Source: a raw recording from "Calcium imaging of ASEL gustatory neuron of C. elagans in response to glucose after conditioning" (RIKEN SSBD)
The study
Adult C. elegans expressing the FRET calcium indicator YC2.60 in the taste neuron ASEL are kept overnight on NaCl-free plates with 100 mM glucose (conditioned) or without (naive), then held in a microfluidic device while glucose at the nose is stepped down and back up.

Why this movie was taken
It is one of several recordings comparing naive wild type, conditioned wild type and conditioned unc-13(e51), a mutant defective in synaptic transmission. This worm is conditioned unc-13(e51). Three panels show the same field of the head: CFP (left), YFP (middle), YFP/CFP ratio (right; blue 1.6 or less, lower calcium, to red 3.9 or more, higher calcium; brightness follows total fluorescence). 241 frames, about 0.546 s apart, 0 to about 131 s; 0.4 µm per pixel. Glucose is 15 mM, drops to 0 mM at about frame 101 (55 s), and returns to 15 mM at about frame 201 (109 s); switch frames are inferred from the protocol. Images are background-subtracted and smoothed, without motion, bleaching or bleed-through correction. Movement and focus change brightness; colour at dim edges or in autofluorescent tissue is not a calcium readout.

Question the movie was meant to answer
Does the YFP/CFP ratio in ASEL change when glucose is removed or restored in this conditioned mutant, and if so, when and in which direction?

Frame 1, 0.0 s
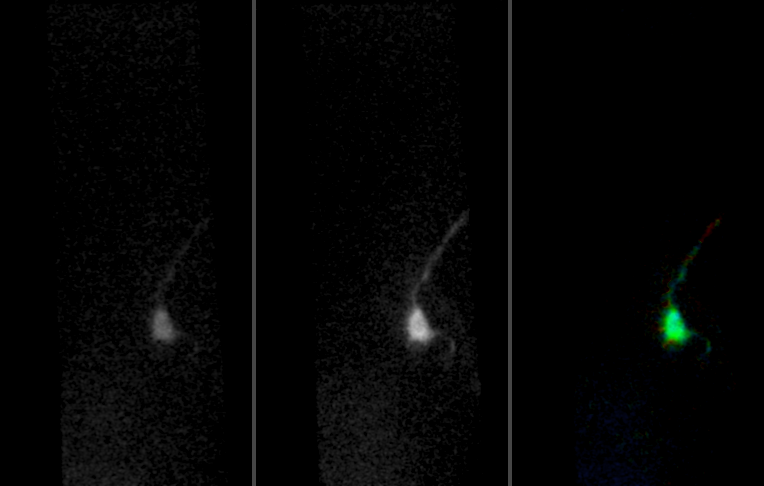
ASEL, the left ASE taste neuron, normally senses the outside through a ciliated dendritic ending at the nose and passes signals along its axon to the nerve ring. For salt, other work shows that ASEL is excited by NaCl increases through cGMP-gated channels, with calcium entry following depolarization. How it detects glucose is less clear.

YC2.60 reports calcium because calcium-bound calmodulin folds onto the M13 peptide, bringing CFP close to YFP. FRET then raises YFP and lowers CFP, so the ratio climbs with calcium. The unc-13(e51) mutation impairs synaptic vesicle priming. A glucose-evoked change here would therefore suggest that ASEL can respond without normal fast synaptic input, although neuropeptide signalling could persist.

The conditioned neuron is now bathed in 15 mM glucose, well before the expected removal near 55 s. Its soma has a fairly uniform mid-scale ratio, roughly 2.5 to 2.8, indicating intermediate calcium rather than an extreme of the display. A long process, probably the dendrite, leaves toward the nose, and a short hooked one is probably the axon. Their patchy ratios come from weak signal, so the soma is the reliable readout. One frame cannot show whether this baseline is steady.

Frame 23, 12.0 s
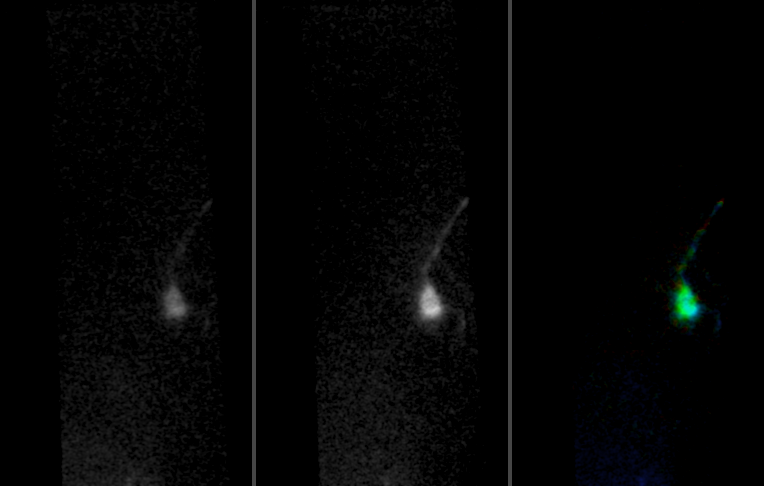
ASEL stays near its intermediate calcium level while glucose is held at 15 mM, with at most a slight early decline. The soma ratio slips by perhaps 0.1 to 0.3 over the first 8 to 10 s, then partly recovers by 12 s, when one flank of the soma reads higher than the side bearing the probable axon. No stimulus has changed, so this is not a glucose response.

A small fall in resting calcium is possible, for instance as the neuron settles after excitation light comes on. Two other explanations are as likely: faster bleaching of YFP than CFP, which lowers the ratio without any calcium change, and motion. The soma slides several micrometres toward the nose, probably because the worm is moving its head in the channel, and a slight mismatch between the CFP and YFP images could create the split across the soma. A calcium response at the switch should therefore exceed this wander and involve the whole soma.

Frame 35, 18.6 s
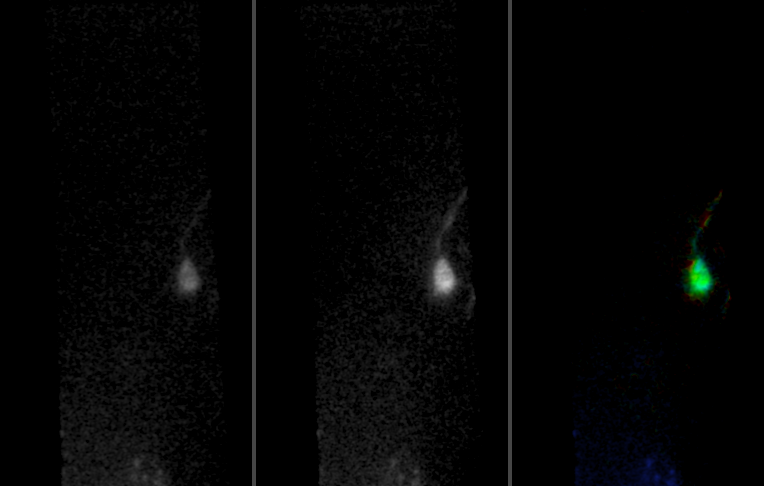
ASEL holds its intermediate calcium level in steady 15 mM glucose, with no sustained rise or fall. The soma ratio climbs slightly to about 2.7 by 14.2 s, dips to about 2.4 at 16.4 s, and is back near 2.6 at 18.6 s. Small spontaneous calcium fluctuations could do this, but so could movement, because the dips are brief and the soma is still being carried noseward, by more than half its own length.

The flank-to-flank split seen at 12 s is gone a second later, which favours image mismatch or noise over a standing calcium gradient. The recovery also argues against progressive bleaching as the main cause of the early dip.

The worm is probably pushing its head forward: the dendrite bends near the soma, and granular, low-ratio tissue enters behind it, probably autofluorescent anterior gut rather than calcium signal. This back-and-forth of a few tenths is the baseline against which glucose removal must be judged.

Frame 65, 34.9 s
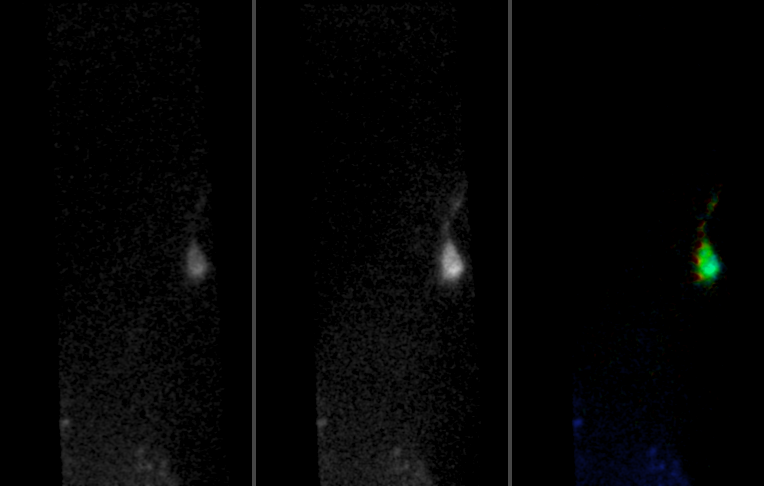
ASEL shows a slow, modest wander in its calcium signal while glucose stays at 15 mM, and ends where it began. The soma ratio dips to about 2.4 at 21.3 s, climbs over roughly 7 s to about 2.9 at 28.4 to 29.5 s, and is back near 2.6 by 32.2 s. Most of the soma takes part, so a small spontaneous calcium fluctuation is plausible. In an unc-13 mutant it would probably arise within ASEL or from residual peptide signalling rather than normal fast synaptic input.

Movement remains an alternative, because the ratio peaks just as the soma makes a small noseward excursion and falls as it slides back. The probable axon is lost from view because the head carries it out of the imaged field, not because the neuron changes. At 34.9 s one flank again reads higher than the other, best explained by CFP and YFP mismatch as the head moves.

The pre-removal range is therefore wider than earlier notes suggested, about half a ratio unit. A glucose response must be larger, or more sustained and time-locked to the switch.

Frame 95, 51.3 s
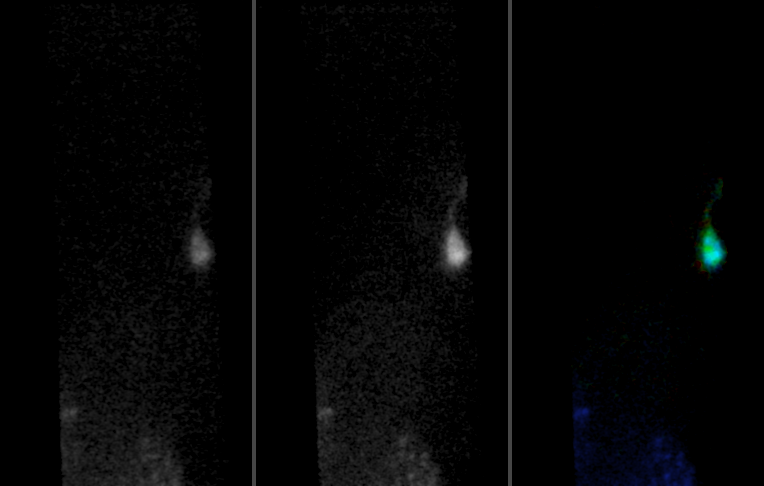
ASEL's calcium signal drifts down to the low end of its resting range before glucose is due to be removed. The soma ratio wanders between about 2.5 and 2.85 until 44.8 s, falls to about 2.4 by 45.8 s, touches 2.2 at 49.1 s, the lowest value so far, and is about 2.3 at 51.3 s. CFP brightens slightly as YFP dims, and the soma barely moves between 45.8 and 51.3 s, so a small fall in calcium explains this better than motion.

Fewer open channels or more calcium clearance would fit. The dip is a little deeper than the one at 21.3 s and lasts several seconds rather than one or two. Some YFP bleaching cannot be excluded, though it should not act so abruptly.

The decline starts about 10 s before the inferred switch, so it is probably not a glucose response. It does mean ASEL approaches the switch low: a further slow decrease would be hard to credit to glucose removal, whereas a sharp rise would stand out.

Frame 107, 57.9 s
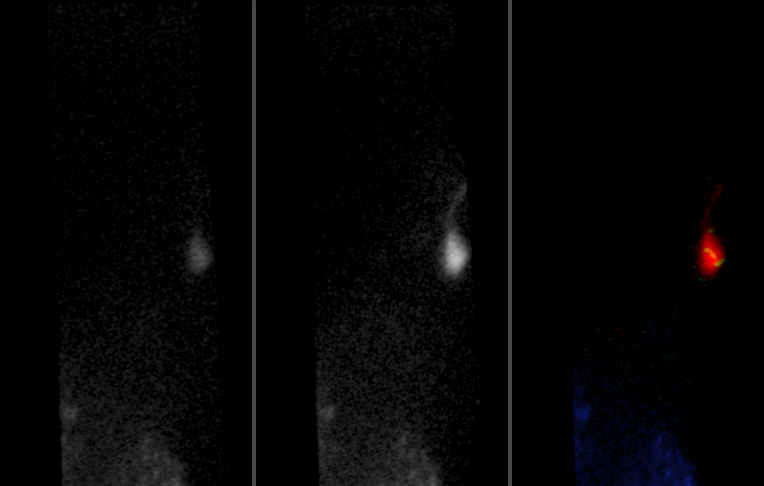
ASEL responds to glucose removal with a fast, large calcium rise. The soma ratio is still about 2.6 at 54.6 s, reaches 3.3 at 55.1 s and 3.8 at 55.7 s, and peaks near 4.3 at 56.8 s. The ratio scale stops at 3.9, but the separate CFP and YFP signals show the peak. CFP drops by about a third while YFP rises by about a tenth, the reciprocal change expected of FRET, which movement or bleaching would not readily produce. The dendrite's ratio rises too, though its signal is weak.

Removing glucose probably depolarizes ASEL and opens voltage-gated calcium channels; the sensor cannot show which channels. In other work, salt steps trigger all-or-none depolarization in ASEL that depends on the L-type channel EGL-19 [PMC6401061], which would suit so abrupt a rise. This is an off-response, in contrast to ASEL's known excitation by NaCl increases. Its presence in unc-13 favours sensing by ASEL itself, although peptide input or an osmotic effect remains possible.

By 57.9 s the ratio has eased to about 4.0, so clearance is probably just beginning. The earlier fall had already reversed before the switch.

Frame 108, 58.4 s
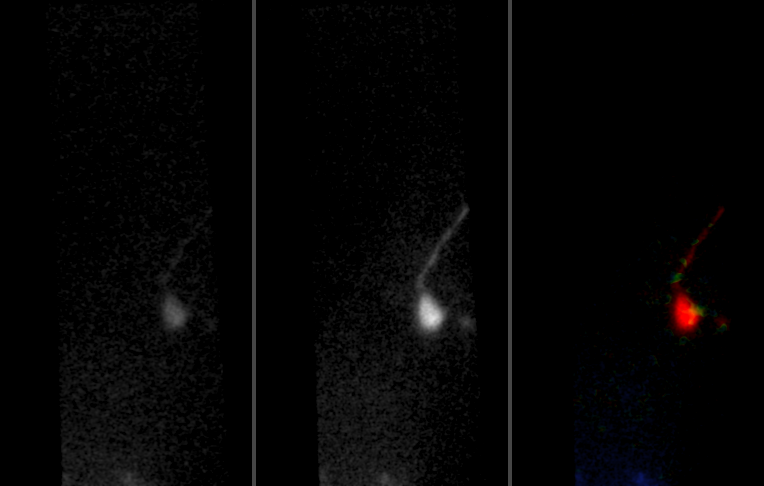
ASEL keeps its calcium high nearly 4 s after glucose removal, though slightly below the peak. The soma ratio is about 4.0, the same as at 57.9 s and down from about 4.3 at 56.8 s, so calcium entry is no longer outrunning clearance; slow calcium release from the sensor could also prolong the signal. The lower patches seen across the middle of the soma at 57.9 s are now mostly confined to one flank, so their position probably reflects noise or CFP and YFP mismatch, even if the overall easing is real.

The head also jerks back from the nose, a movement that began at 57.9 s, and carries the soma by more than its own length in this one frame; the autofluorescent tissue behind it largely leaves view. The high ratio survives this shift, so it is not an artefact of one position or focus. The dendrite, now straighter and clearer, also reads high apart from noisy patches.

Strong unc-13 mutants are severely uncoordinated, so the jerk may be residual muscle activity or a pressure change; nothing here shows that ASEL drove it.

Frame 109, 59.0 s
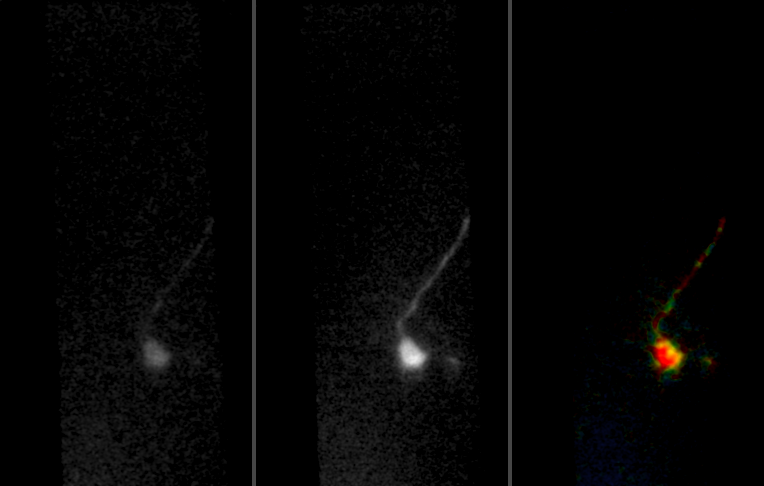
ASEL still holds high calcium more than 4 s after glucose removal, but its signal is now falling. The soma ratio averages about 3.7 to 3.8, down from about 4.0 at 58.4 s and a peak near 4.3 at 56.8 s. The flank nearer the probable axon reads about 3.5 to 3.6, while much of the other half is still near or above 3.9. Even the lower flank is well above the 2.2 to 2.9 resting range, so the off-response clearly persists. Calcium pumps and exchangers are probably starting to outpace entry.

Image mismatch is the likelier explanation of the flank-to-flank split. The head withdraws further, carrying the soma roughly another soma length from the nose, and the lower flank is the one already marked at 58.4 s. A real calcium difference across so small a soma would probably even out quickly.

The dendrite is drawn along with the soma, still kinked where it joins. Taken along its length it still reads high, and its low patches lie where CFP is barely detectable, so they do not show local calcium loss.

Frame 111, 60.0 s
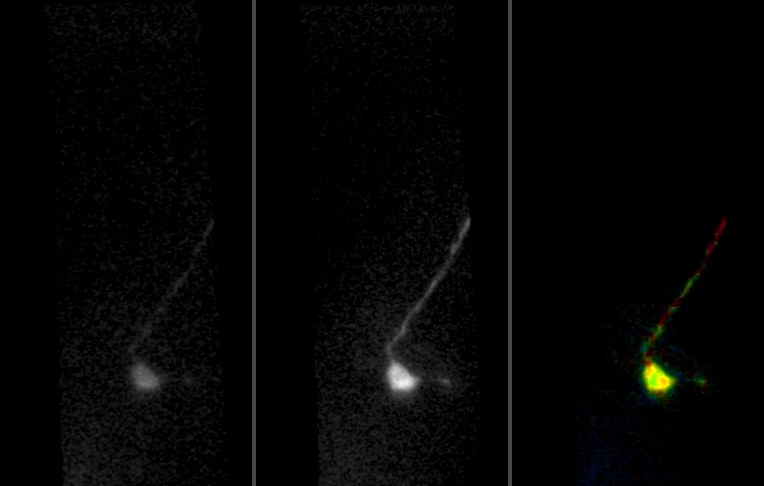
ASEL is now clearing calcium, so its off-response is transient even though glucose is still absent. The soma ratio falls from about 3.7 to 3.8 at 59.0 s to about 3.6 at 59.5 s and about 3.3 at 60.0 s, still above the 2.2 to 2.9 resting range. CFP brightens by nearly a fifth while YFP hardly changes, which fits less FRET. Calcium entry has probably waned, through adaptation of sensing or channel inactivation, letting pumps and exchangers dominate. Because YC2.60 binds calcium tightly and releases it slowly, calcium itself may have begun falling earlier.

The flank near the probable axon, lower at 59.0 s, is now slightly the higher one. That reversal favours mismatch or noise for the split, whereas the drop across the whole soma continues the decay under way since the peak. The head is still withdrawing, but more slowly, so movement should distort the rate less than before.

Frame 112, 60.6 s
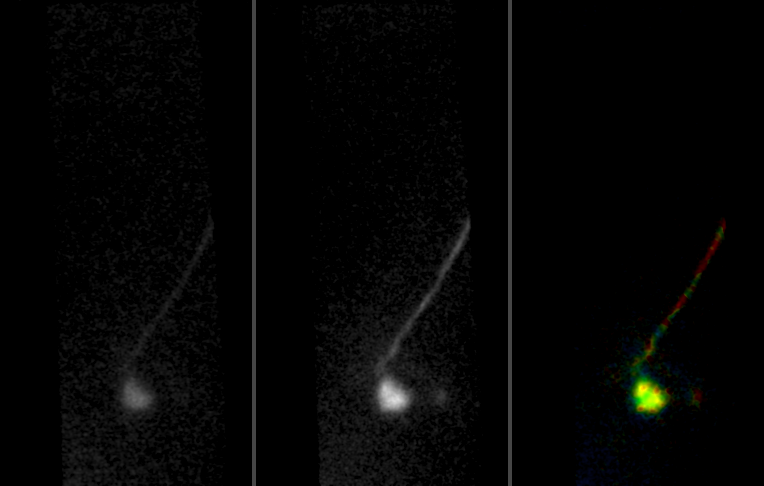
ASEL probably continues to clear calcium about 6 s after glucose removal, more slowly than over the previous half-second. Most of the soma now reads about 3.0 to 3.3, averaging just under 3.2, down from about 3.3 and still above the resting range of 2.2 to 2.9. This step alone is no larger than the earlier flicker, but it extends a fall running in the same direction since the peak. Slowing would be expected as calcium nears baseline and the driving excess shrinks, and slow calcium release from YC2.60 could also stretch the tail.

The small high-ratio spots around the soma's rim do not match those at 60.0 s, so they are probably noise or CFP and YFP mismatch rather than local calcium entry. The head is still withdrawing, carrying the soma back by about half its length, and the probable axon blurs with the movement. The dendrite's patches remain too weak to show whether it recovers with the soma.

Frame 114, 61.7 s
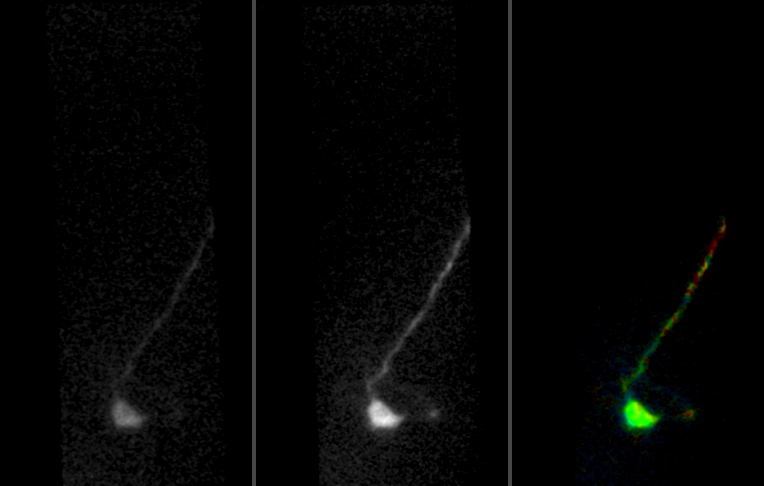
ASEL has brought its calcium back to the top of the resting range about 7 s after glucose removal, so this first off-response is a brief pulse, though glucose is still absent. The soma ratio is about 3.0 to 3.1 at 61.1 s, highest on the flank toward the probable axon, and a more even 2.8 to 2.9 at 61.7 s, not yet down to the 2.6 seen at the switch. CFP brightens while YFP holds, as expected when calcium leaves the sensor and FRET falls.

So far ASEL seems to signal the drop in glucose rather than its continued absence, probably because sensing adapts or calcium channels inactivate while pumps and exchangers clear the load. No undershoot is visible.

The head withdraws by roughly another half soma length, and the soma looks sharper, so loss of focus is unlikely to explain the recovery. The dendrite's ratio comes down with the soma when taken along its length, so calcium probably falls in both, though its individual patches remain too weak to interpret.

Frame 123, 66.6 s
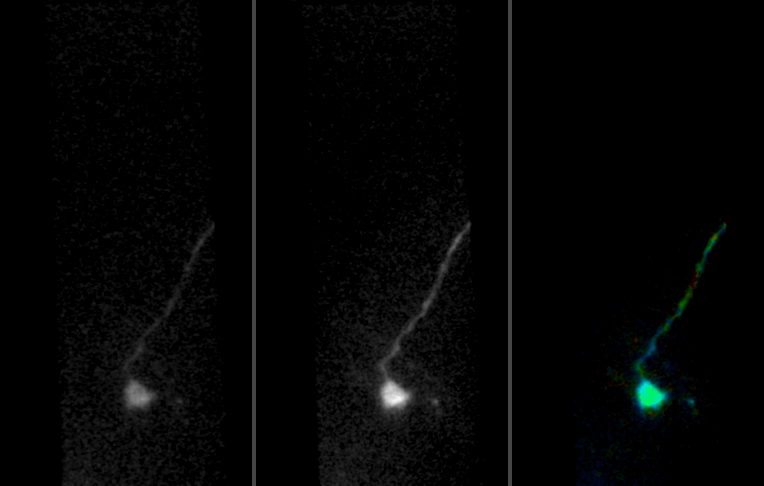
ASEL finishes clearing its first calcium pulse and settles toward the low end of its resting range. The soma ratio falls from about 2.8 to 2.9 at 61.7 s to about 2.5 by 63.9 s, then stays near 2.4 to 2.5 through 66.6 s, about 12 s after glucose removal, so the recovery described at 61.7 s was not yet complete. This tail is slower than the drop between 59.0 and 60.0 s, as expected when pumps and exchangers remove the last excess calcium and YC2.60 releases it slowly.

The ratio ends slightly below the 2.6 seen at the switch but above the dips before it, so there is no true undershoot. The soma holds nearly still for most of the decline, moving noseward only near the end, which argues against motion as its cause, and CFP brightens throughout the fall, as expected of less FRET.

The dendrite falls to about the same ratio as the soma, so it recovers too. Nothing suggests a sustained response to glucose absence.

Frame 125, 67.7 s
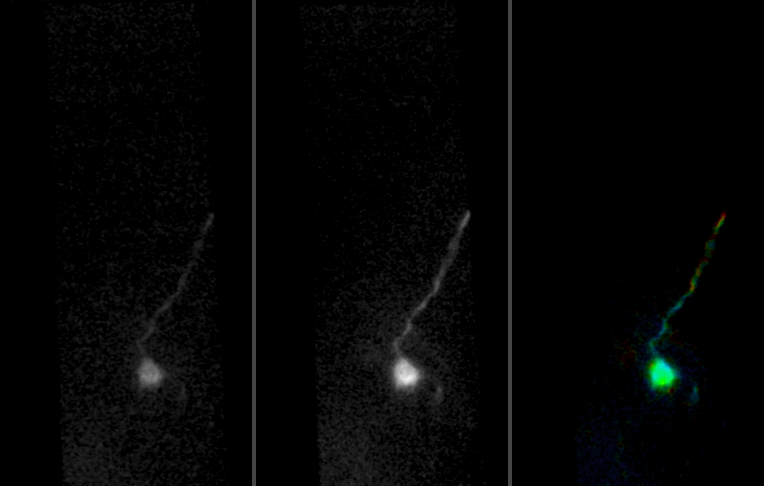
ASEL stays at resting calcium about 12.5 s after glucose removal, with no second response. The soma ratio rises from about 2.4 to 2.5 at 66.6 s to about 2.6 to 2.7 at 67.1 s, then eases to about 2.5 to 2.6 at 67.7 s. This step is within the flicker seen before the switch, so it is not an event. It does make the low value at 66.6 s look less like a lasting undershoot, and argues against bleaching as its only cause.

The head is moving toward the nose again, carrying the soma by most of its own length, so the patchy higher ratio along the soma's edges is probably CFP and YFP mismatch. The dendrite becomes wavier near the soma, as expected if that movement slackens it, and the probable axon's hook comes back into view. The dendrite's higher distal patches lie where CFP is weak, so they do not show renewed calcium entry.

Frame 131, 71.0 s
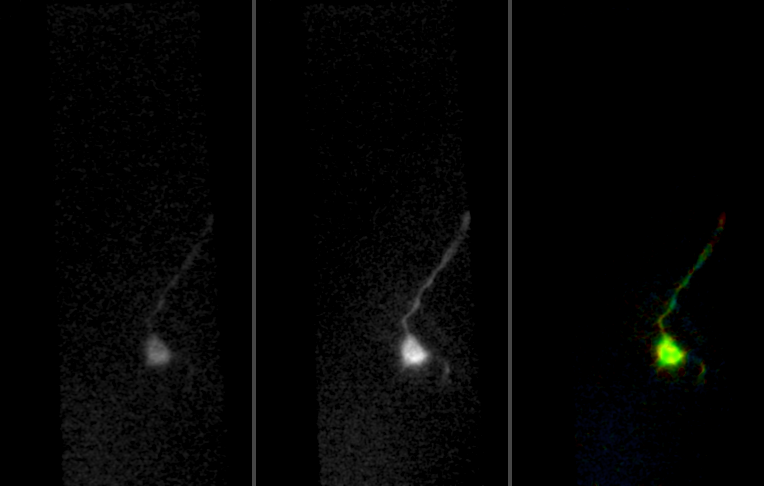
ASEL fires a second, smaller calcium rise about 13 s after glucose removal, with no scheduled stimulus change. The soma ratio climbs from about 2.5 at 67.7 s to 2.8 to 2.9 at 68.2 s and peaks near 3.4 at 69.3 s, then eases to about 3.0 to 3.1 at 71.0 s. This exceeds the 2.2 to 2.9 pre-removal range and involves the whole soma. CFP dims while YFP rises slightly, as expected of more FRET, so the continuing noseward drift is unlikely to explain it. The dendrite's ratio rises with the soma.

Calcium channels have probably reopened briefly, either because ASEL is more excitable without glucose or spontaneously; peptide input or uneven flow at the nose could also contribute. The slower fall fits clearance plus slow calcium release from YC2.60.

The idea at 61.7 s that ASEL signals only the drop in glucose now needs qualifying, since activity recurs during its absence.

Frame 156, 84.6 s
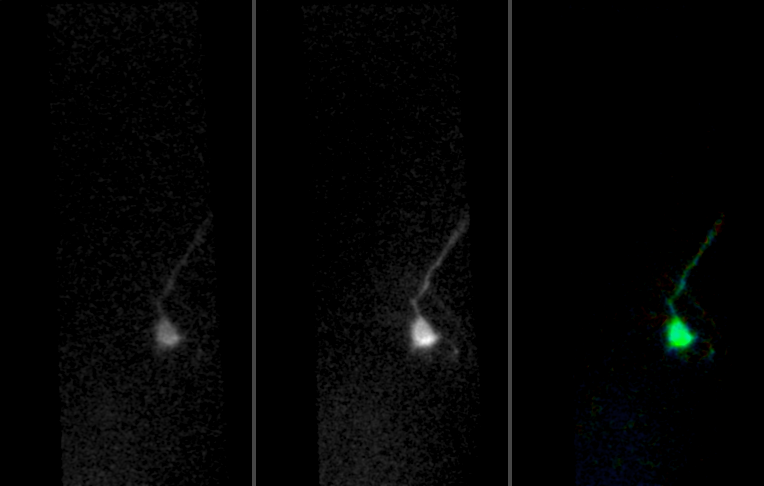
ASEL ends its second calcium rise, dips to the bottom of its earlier resting range, then returns to mid-range while glucose is still absent. The soma ratio falls from about 3.0 to 3.1 at 71.0 s to about 2.6 by 73.1 s, then more slowly to about 2.2 at 77.0 to 77.5 s. It climbs back through 2.4 to about 2.6 by 82.4 s and is still 2.5 to 2.6 at 84.6 s.

The whole soma takes part, and the dendrite also reads lower around the minimum. Pumps and exchangers are probably outpacing reduced calcium entry; a brief hyperpolarization, perhaps through calcium-activated potassium channels, is a guess. The dip is no deeper than the one at 49.1 s, before removal, so slow spontaneous wander remains possible. Its reversal argues against bleaching, and the soma hardly moves around the minimum, so motion explains it poorly. Glucose absence therefore still produces no sustained calcium elevation in this worm, only intermittent activity.

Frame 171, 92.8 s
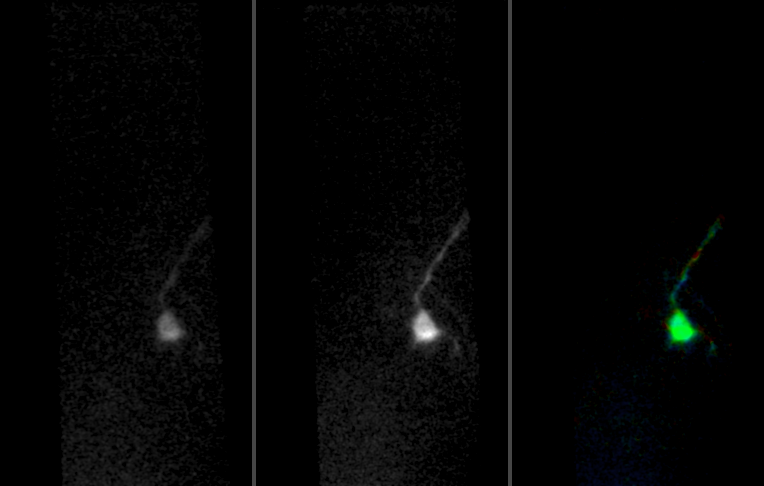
ASEL fires a third calcium pulse, about 32 s after glucose removal and with no scheduled stimulus change. The soma ratio is still about 2.5 at 85.7 s, then reaches 3.1 at 86.2 s and 3.7 at 86.8 s, peaks near 3.8 at 87.9 s, and falls through about 3.1 at 90.1 s to about 2.7 by 91.7 s. CFP dims by about a quarter while YFP brightens, the whole soma takes part, and it only drifts slowly, so a real calcium rise is the best reading. The dendrite's ratio rises and falls alongside.

This pulse exceeds the second but stays below the first, near 4.3, which weakens the idea of a simple fading aftermath. No comparable pulse was seen in the 55 s before removal, so glucose absence probably makes ASEL more excitable, letting voltage-gated calcium channels reopen repeatedly between periods of clearance. The abrupt onset would suit regenerative depolarization of the kind salt evokes in ASEL [PMC6401061]. Spontaneous bursting, residual peptide input or uneven flow remain possible, and one worm cannot decide between them.

The head starts to slip back from the nose only as the pulse is ending, from about 92 s.

